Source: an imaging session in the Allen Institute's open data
# A sprinting mouse moves its eye, and its visual cortex swaps cells

Every five seconds or so, the mouse in this session broke into a sprint, slowed, stopped, licked a spout and set off again. Many picture-driven neurons in its primary visual cortex waxed and waned with that cycle. One responded four times more strongly in a sprint than at a slow pace, and another three times less. This looks like the familiar influence of locomotion on cortex.

Most of it had a closer link to something else. The eye often jumped a few degrees one way as the mouse accelerated, then drifted back, or jumped back as it slowed. With that small shift one neuron fell silent and another took over, while the same picture kept flashing. Among the ten strongest picture cells, eye position predicted about twice as much of the flash-to-flash variation as running speed did. Even the most active cell in the field, which seemed to announce that the mouse was stopping, was following the eye.

## The circuit and the experiment

Primary visual cortex (V1) is the first cortical stage of vision. Each excitatory neuron in its layer 2/3 responds to particular patterns in a small region of the retina, its receptive field, and many send the result on to higher visual areas. Local inhibition keeps most of these cells quiet most of the time.

Here 143 excitatory cells (some probably only dendrites) were imaged 175 micrometres deep in V1 of one 16-week-old male mouse, 31 times a second for 75 minutes. They made GCaMP6f, a protein that brightens when a cell fires. Responses are given as percentage increases in brightness, after removing the glow of the neuropil, the surrounding mesh of axons and dendrites. A "transient" is a clear, abrupt brightening, probably a burst of spikes.

The mouse stood head-fixed on a running disc. For an hour, one of eight natural pictures flashed for a quarter of a second every three quarters of a second. The picture repeated until it was replaced by another, and a prompt lick at the change earned water. Licking too early postponed the change. Occasionally a flash was left out. Five minutes of grey screen came before and after the task, and a 30-second film was shown ten times at the end.

The pictures were familiar from eleven earlier sessions. For 55 minutes the mouse caught 143 of 163 changes (88%), typically in 0.40 seconds, and licked on 7 of 23 sham changes. Then it stopped working.

All measurements below come from this one session. Results from other work are named as such.

## The eye follows a cycle of sprints and stops

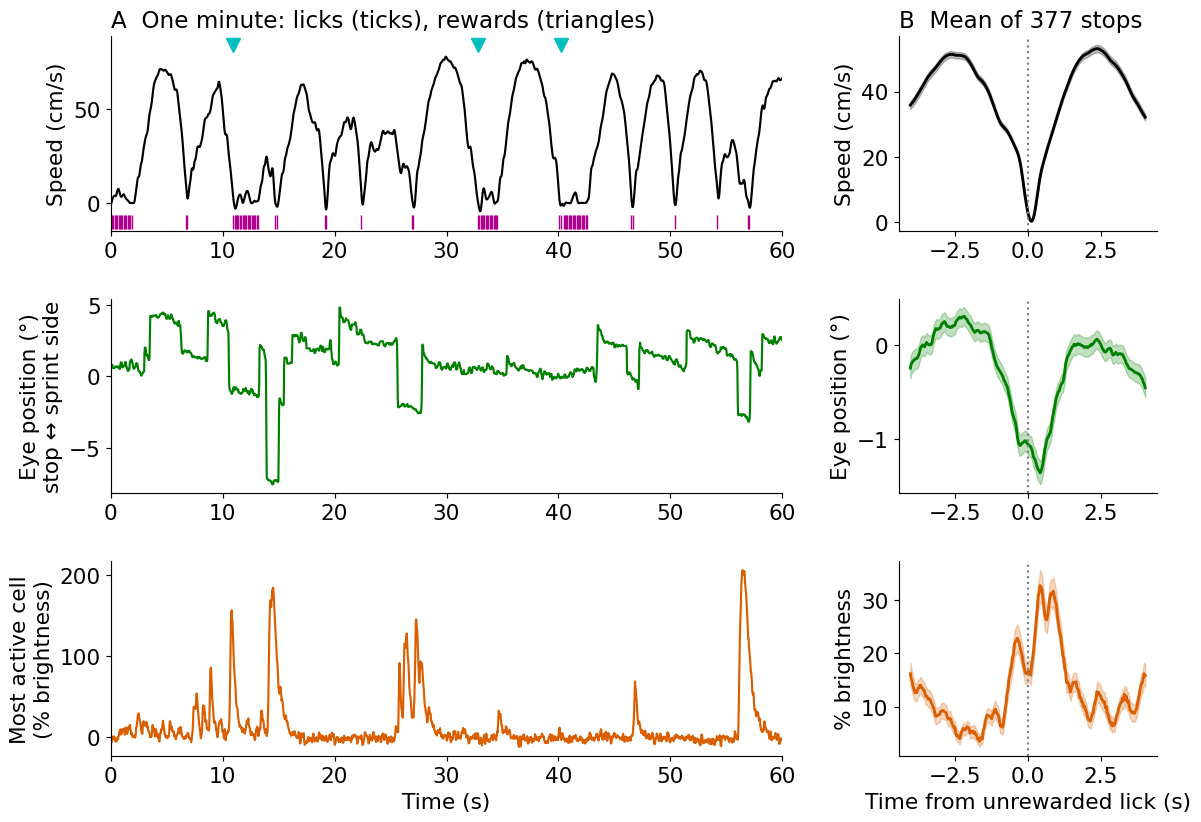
The mouse ran 1.2 kilometres during the task and broke the run with 610 bouts of licking, a median of 5.3 seconds apart. Between bouts it typically reached 68 cm/s. Slowing began about two seconds before the lick, and at the first lick the disc was almost still. Three quarters of the bouts earned nothing.

The eye made 859 horizontal saccades, or rapid jumps, with a median size of roughly 3 degrees. (Angles here rest on an assumed camera scale and eye size.) Their direction was tied to the legs. Of the saccades in one direction, 97% occurred while the mouse was accelerating. Of those in the other, 82% occurred while it was slowing. I call these directions the sprint side and the stop side. Jumps to the sprint side were twice as common, and about half of the return was by slow drift. The eye spent nine tenths of the task within a range of about 7 degrees, creeping some 3 degrees to the sprint side over the hour. It sat 2.5 degrees further to that side above 50 cm/s than below 25 cm/s.

The pupil, the usual sign of arousal, changed little with the cycle. Its diameter differed by less than 1% between those two speeds, though it widened by about 4% in the second after licking ended. The cycle seems to have played out within one continuously alert state.

The cycle is plausibly a way of waiting. No change came within three seconds of a lick, so a sprint fills time in which licking cannot pay. Why the eye joins in is unknown. Other work shows that head-fixed mice couple saccades to attempted head movements (Zahler and colleagues, 2021), so my guess is that it accompanies a change of posture. Two thirds of stops came without a saccade to the stop side, and this looseness allows the effects of eye and legs to be told apart.

## Each picture drives a handful of cells

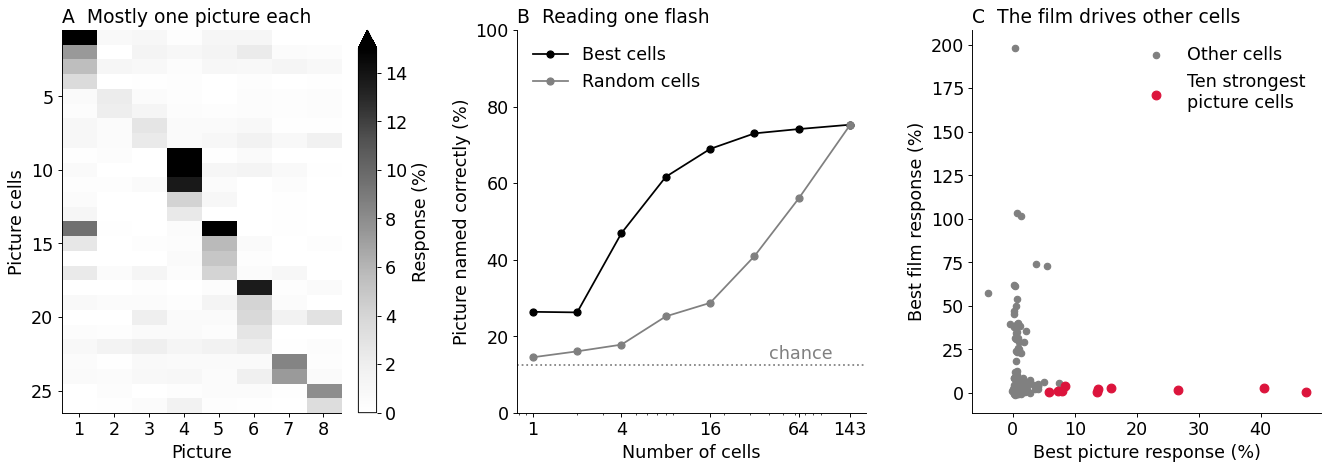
Only 26 cells, 18% of the field, responded reliably to a picture with an average brightening above 2%; a third of the field passed 1%. Of the 26 picture cells, 21 passed the 2% mark for a single picture and five for two. Each picture was the favourite of two to five cells, though two pictures drove none much above 3%. The typical cell in the field produced one transient every three minutes.

The few strong cells were fast and selective. After a change to their picture, the ten strongest typically began to brighten in about 65 milliseconds. They produced a transient on half the flashes of that picture and on 1% of other flashes. The most dependable did so on 95%.

These cells held most of the readable information. From a single flash, the whole population identified the picture 75% of the time on held-out trials, where chance is 12.5%. The 26 picture cells reached 73% and the best eight reached 62%. Eight random cells managed 20 to 25%, and 64 random cells 56%. The 117 remaining cells together reached 35%, probably helped by leftover glow from the neuropil, which responded to all eight pictures.

The quiet majority included many capable cells. The film evoked repeatable responses above 10% in 36 cells, whose median rate during the task had been one transient in ten minutes. Meanwhile the ten strongest picture cells fell from 5.6 transients a minute in the task to 0.1 in the film. Fading is an unlikely cause, since they still gave three quarters of their average response in the task's last ten minutes. Three of the 36 were picture cells, not reliably fewer than chance would give.

This fits earlier findings that a natural image is carried by a small number of highly responsive V1 neurons (Yoshida and Ohki, 2020), and that familiar pictures recruit fewer cells than new ones in this task (Garrett and colleagues, 2020). The probable mechanism is narrow tuning combined with a high threshold, so that a cell fires only when the pattern in its receptive field is nearly right.

## A few degrees of eye position change which cells respond

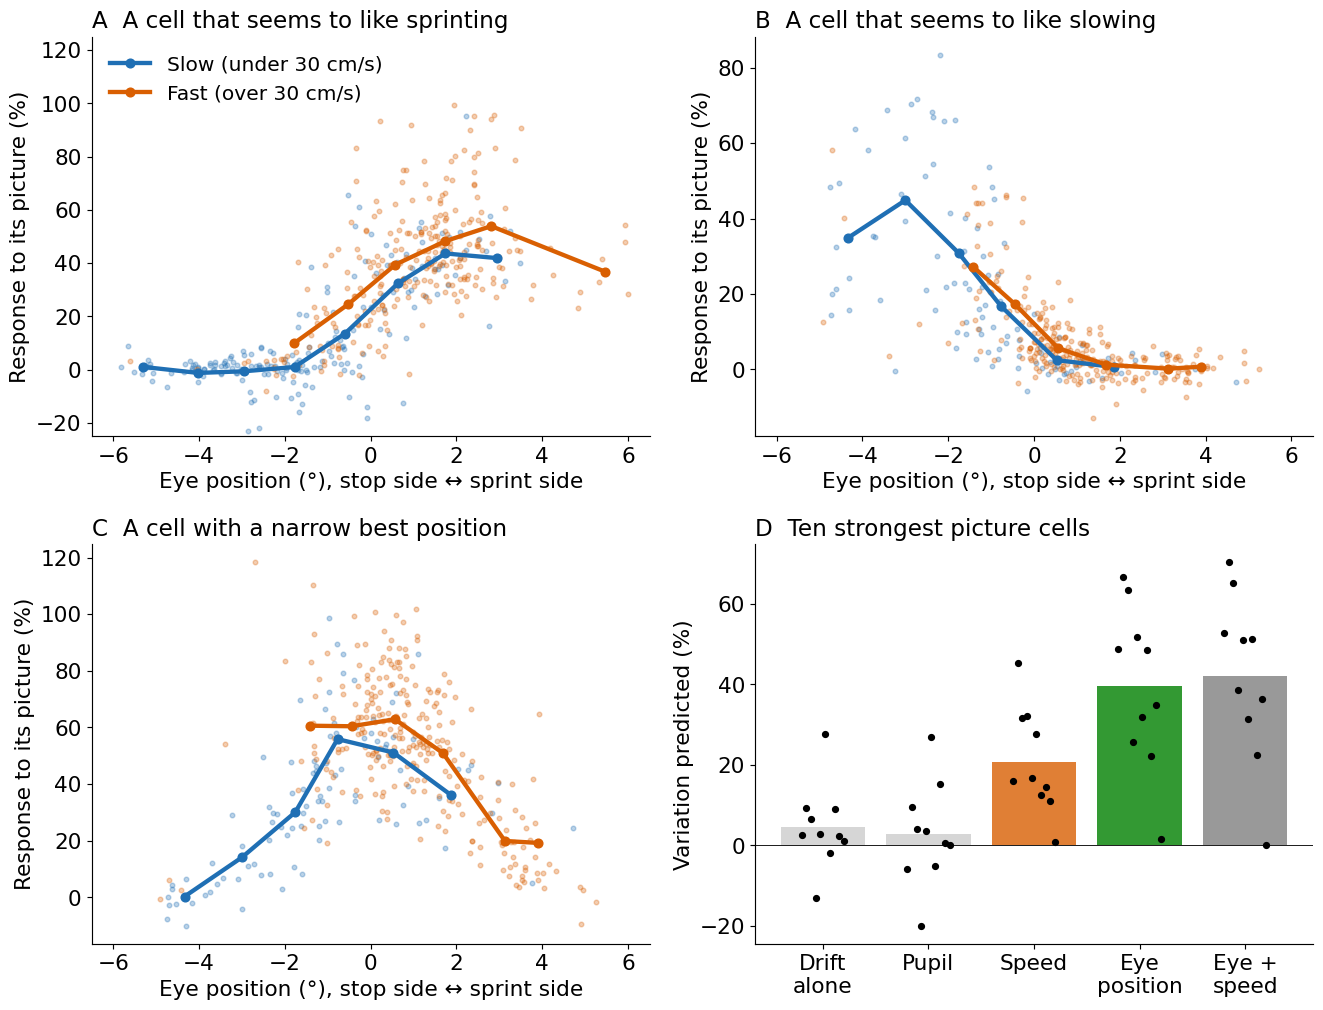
Judged against speed alone, 15 of the 26 picture cells were modulated by running: eight responded more at high speed and seven less. The cell in panel A gave 10% below 25 cm/s and 42% above 50 cm/s. The cell in panel B gave 24% and 8%.

Set against eye position, the slow and fast flashes fall on nearly the same curve. Cell A almost ignored its picture with the eye far to the stop side, and responded vigorously with the eye on the sprint side, even at a slow pace. Cell B did the reverse. The strongest picture cell, in panel C, had a best position near the middle and lost half its response about 2.5 degrees to either side.

Across the ten strongest cells, eye position predicted 40% of the variation between repeats of the preferred picture, on held-out trials. Speed predicted 21%, and the two together 42%. Each figure includes slow drift over the hour, which alone gave 5%. Pupil size gave 3% and sideways movement of the brain under the microscope 10% at most. The eye tracker misjudged the pupil's outline in nearly half the frames, but the result was no weaker in the clean frames alone: 44% for eye position against 12% for speed.

With eye and speed considered together, 17 of the 26 cells depended on eye position, nine favouring the sprint side and eight the stop side. No cell remained significantly suppressed by speed. The eye mostly redistributed activity among cells, and the neuropil's response to most pictures showed little dependence on it.

Some apparent competition between neurons had the same source. Two cells that shared a picture but favoured opposite sides tended to alternate, with a correlation of −0.24. Once eye position, speed and drift were allowed for, it was 0.03. In another pair the opposition was only halved, from −0.44 to −0.21.

The likely mechanism is optical. When the eye turns, the picture slides across the retina and a different contour falls in each receptive field. A cell that needs a particular edge in a particular place can lose it within a few degrees. The alternative is an internal signal of eye position that scales a cell's responses, but that should affect all pictures alike. Cell A, which responded to two pictures, argues against it. It favoured the sprint side for both, but at one eye position it was already near its maximum for one picture and at only a sixth of its maximum for the other. Receptive fields were not mapped, so the optical account remains an inference.

The code therefore mixes what is shown with where the eye points. For three of the eight pictures, just two to five cells predicted about half or more of the variation in eye position; for the other five they predicted about a third or less. The picture was identified on 80% of repeats with the eye near its usual position, but on 58% with it far to the stop side.

## Running keeps a modest effect of its own

Eye position did not explain everything. The four strongest picture cells still responded significantly more at higher speed. At matched eye position, sprinting rather than running slowly raised the response in eight of the ten strongest cells, by a median across the ten of 28% of a cell's average response. Even cell B, apparently suppressed by running, showed a small if uncertain increase. One strong cell was predicted better by speed than by the eye.

This remainder resembles the known enhancement of V1 responses by locomotion, which involves several classes of inhibitory neuron (Dipoppa and colleagues, 2018). Two cautions apply. Error in measuring the eye could leave some of its effect credited to speed. And this mouse was moving for 91% of the task, so the comparison is between slow and fast running. The step from rest to running, which most studies measure, could be much larger.

## The most active cell follows saccades in one direction

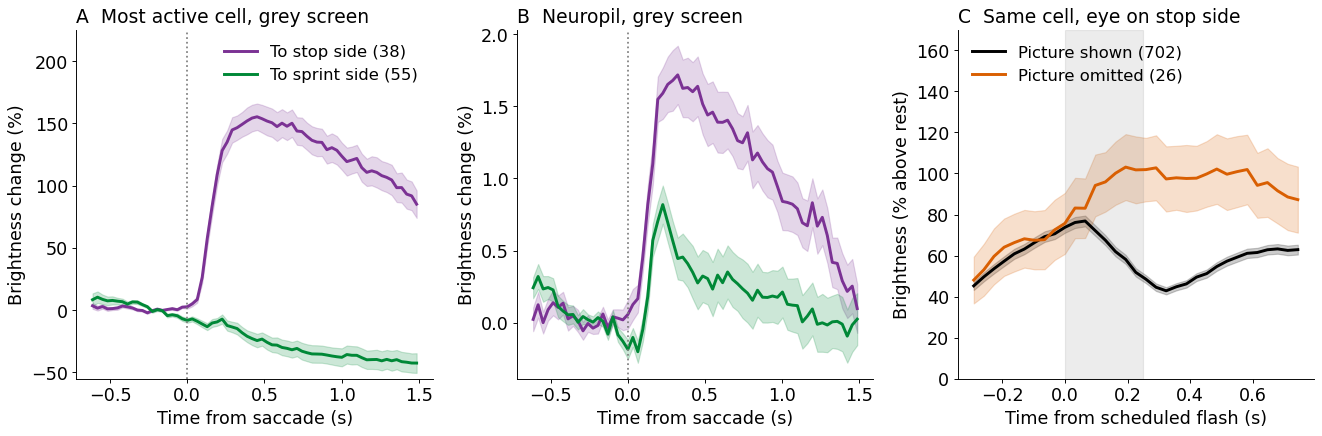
The cell with the most transients during the task was not a picture cell. It tended to fire around stops, but stopping was not enough. Its brightness averaged 70% above rest at unrewarded stops with a saccade to the stop side, and 10% or less at stops without one.

It needed no picture. On the plain grey screen it responded to 37 of 38 clear, isolated saccades to the stop side, brightening by 145% on average, and to 2 of 55 the other way. During the task the proportions were 74% and 3%. Larger saccades gave larger responses. The rise became clear about a tenth of a second after the eye moved and faded over the following seconds.

Pictures suppressed it, all eight of them. With the eye on the stop side, a flash pulled its brightness from 76% above rest to 45%. When the flash was omitted, it stayed high.

Few other cells responded, but the surrounding tissue shared the saccade signal. On the grey screen the neuropil brightened by 1.5% after saccades to the stop side (1.1% well away from this cell) and 0.5% after the opposite ones. An eye movement across a blank screen could thus excite the neuropil about as much as a repeated picture, which gave 1.3%.

Two mechanisms could produce this. Mouse V1 is known to receive a direction-specific, non-visual saccade signal from the pulvinar nucleus of the thalamus, which begins before the eye moves (Miura and Scanziani, 2022). Alternatively, the saccade may sweep an edge or some uneven shading across the receptive field. The cell's delay suits a visual cause, but one fixed edge fits poorly: the cell answered jumps that landed anywhere across about 10 degrees, and their size mattered more than their destination. A recording in darkness would decide.

## A change stands out because repeats are weakened

The picture cells showed the standard result for this task. A newly changed picture evoked 1.5 times the response to a long-repeated one, and 21 of the 26 cells leaned that way. Eye position predicted no such increase. A single omitted flash, which lengthened the grey gap from 0.5 to 1.25 seconds, raised the next response to 1.3 times the usual level with no change of picture. Some of that is the previous response's glow having longer to fade. Allowing for it, a short rest supplies about a third of the advantage of a change. Other work proposes that this kind of adaptation, perhaps through depression of recently used synapses, supplies the task's short-term memory (Hu and colleagues, 2021).

The decline was not smooth. The second flash of a new picture gave only 0.6 times the usual response, the third 1.0, and the next two about 1.2. The dip coincided with stopping to drink, and tended to be deeper after caught changes than missed ones (0.52 against 0.76). In the last five minutes, when the mouse ran straight through the changes, the picture cells showed no dip. It therefore seems tied to the animal's reaction to a change, not to repetition alone.

Omissions themselves evoked little. One cell fired significantly more often during them, and on only 14 of 159.

## The legs predict a lick better than these cells do

Whether the mouse would lick at an unchanged picture depended heavily on where it was in its cycle. It licked at 41% of repeats that arrived when it was below 25 cm/s, and at 2% of those arriving above 50 cm/s. A real change could still interrupt a sprint: it caught 11 of 17 at high speed, compared with 84 of 90 at low speed.

On a scale where 0.5 is chance and 1 is perfect, running just before a flash predicted a false lick with a score of 0.80. The cell population scored 0.71, the picture cells 0.55 and the pupil 0.49. The cells added nothing once running and time since the last lick were known. Brain movement alone scored 0.81, so even their apparent foresight may be a trace of the body braking. Picture responses were not enlarged before false licks, which argues against the mouse being fooled by a change-sized response in these cells.

Nor had these cells failed to register missed pictures. The population identified the new picture on 19 of the 20 changes missed while the mouse was working, and on 87% of those it caught. There are hints that vision still mattered. Fifteen of the 20 misses involved changes to just two pictures, and the change response was somewhat smaller on misses (1.3 against 1.6 times a repeat), a difference just short of significance.

In the last five minutes the mouse ignored all 32 changes. It kept running at 39 cm/s and its pupil did not shrink. The picture cells responded at about nine tenths of their level in the preceding quarter of an hour, and the population still identified 23 of the 32 new pictures. The mouse had probably drunk enough, and whatever ended its responding seems to have acted beyond these cells.

## What this suggests

In this patch of layer 2/3, a familiar picture was represented by a few cells whose membership depended on where the eye pointed. That could pose a problem for any circuit that detects change by noticing freshly active neurons, because a saccade also brings in fresh ones. False licks were more common just after an eye shift, 37% against 15%, but only after shifts to the stop side, which accompany braking. With the running cycle allowed for, the remaining 8 percentage points were only marginally significant. My guess is that later stages pool over many receptive-field positions, or use a saccade signal to discount the shift.

One mouse with a pronounced running habit cannot show how general this is. It does show that a neuron can appear excited or suppressed by running largely because the animal's gaze shifts when it runs.

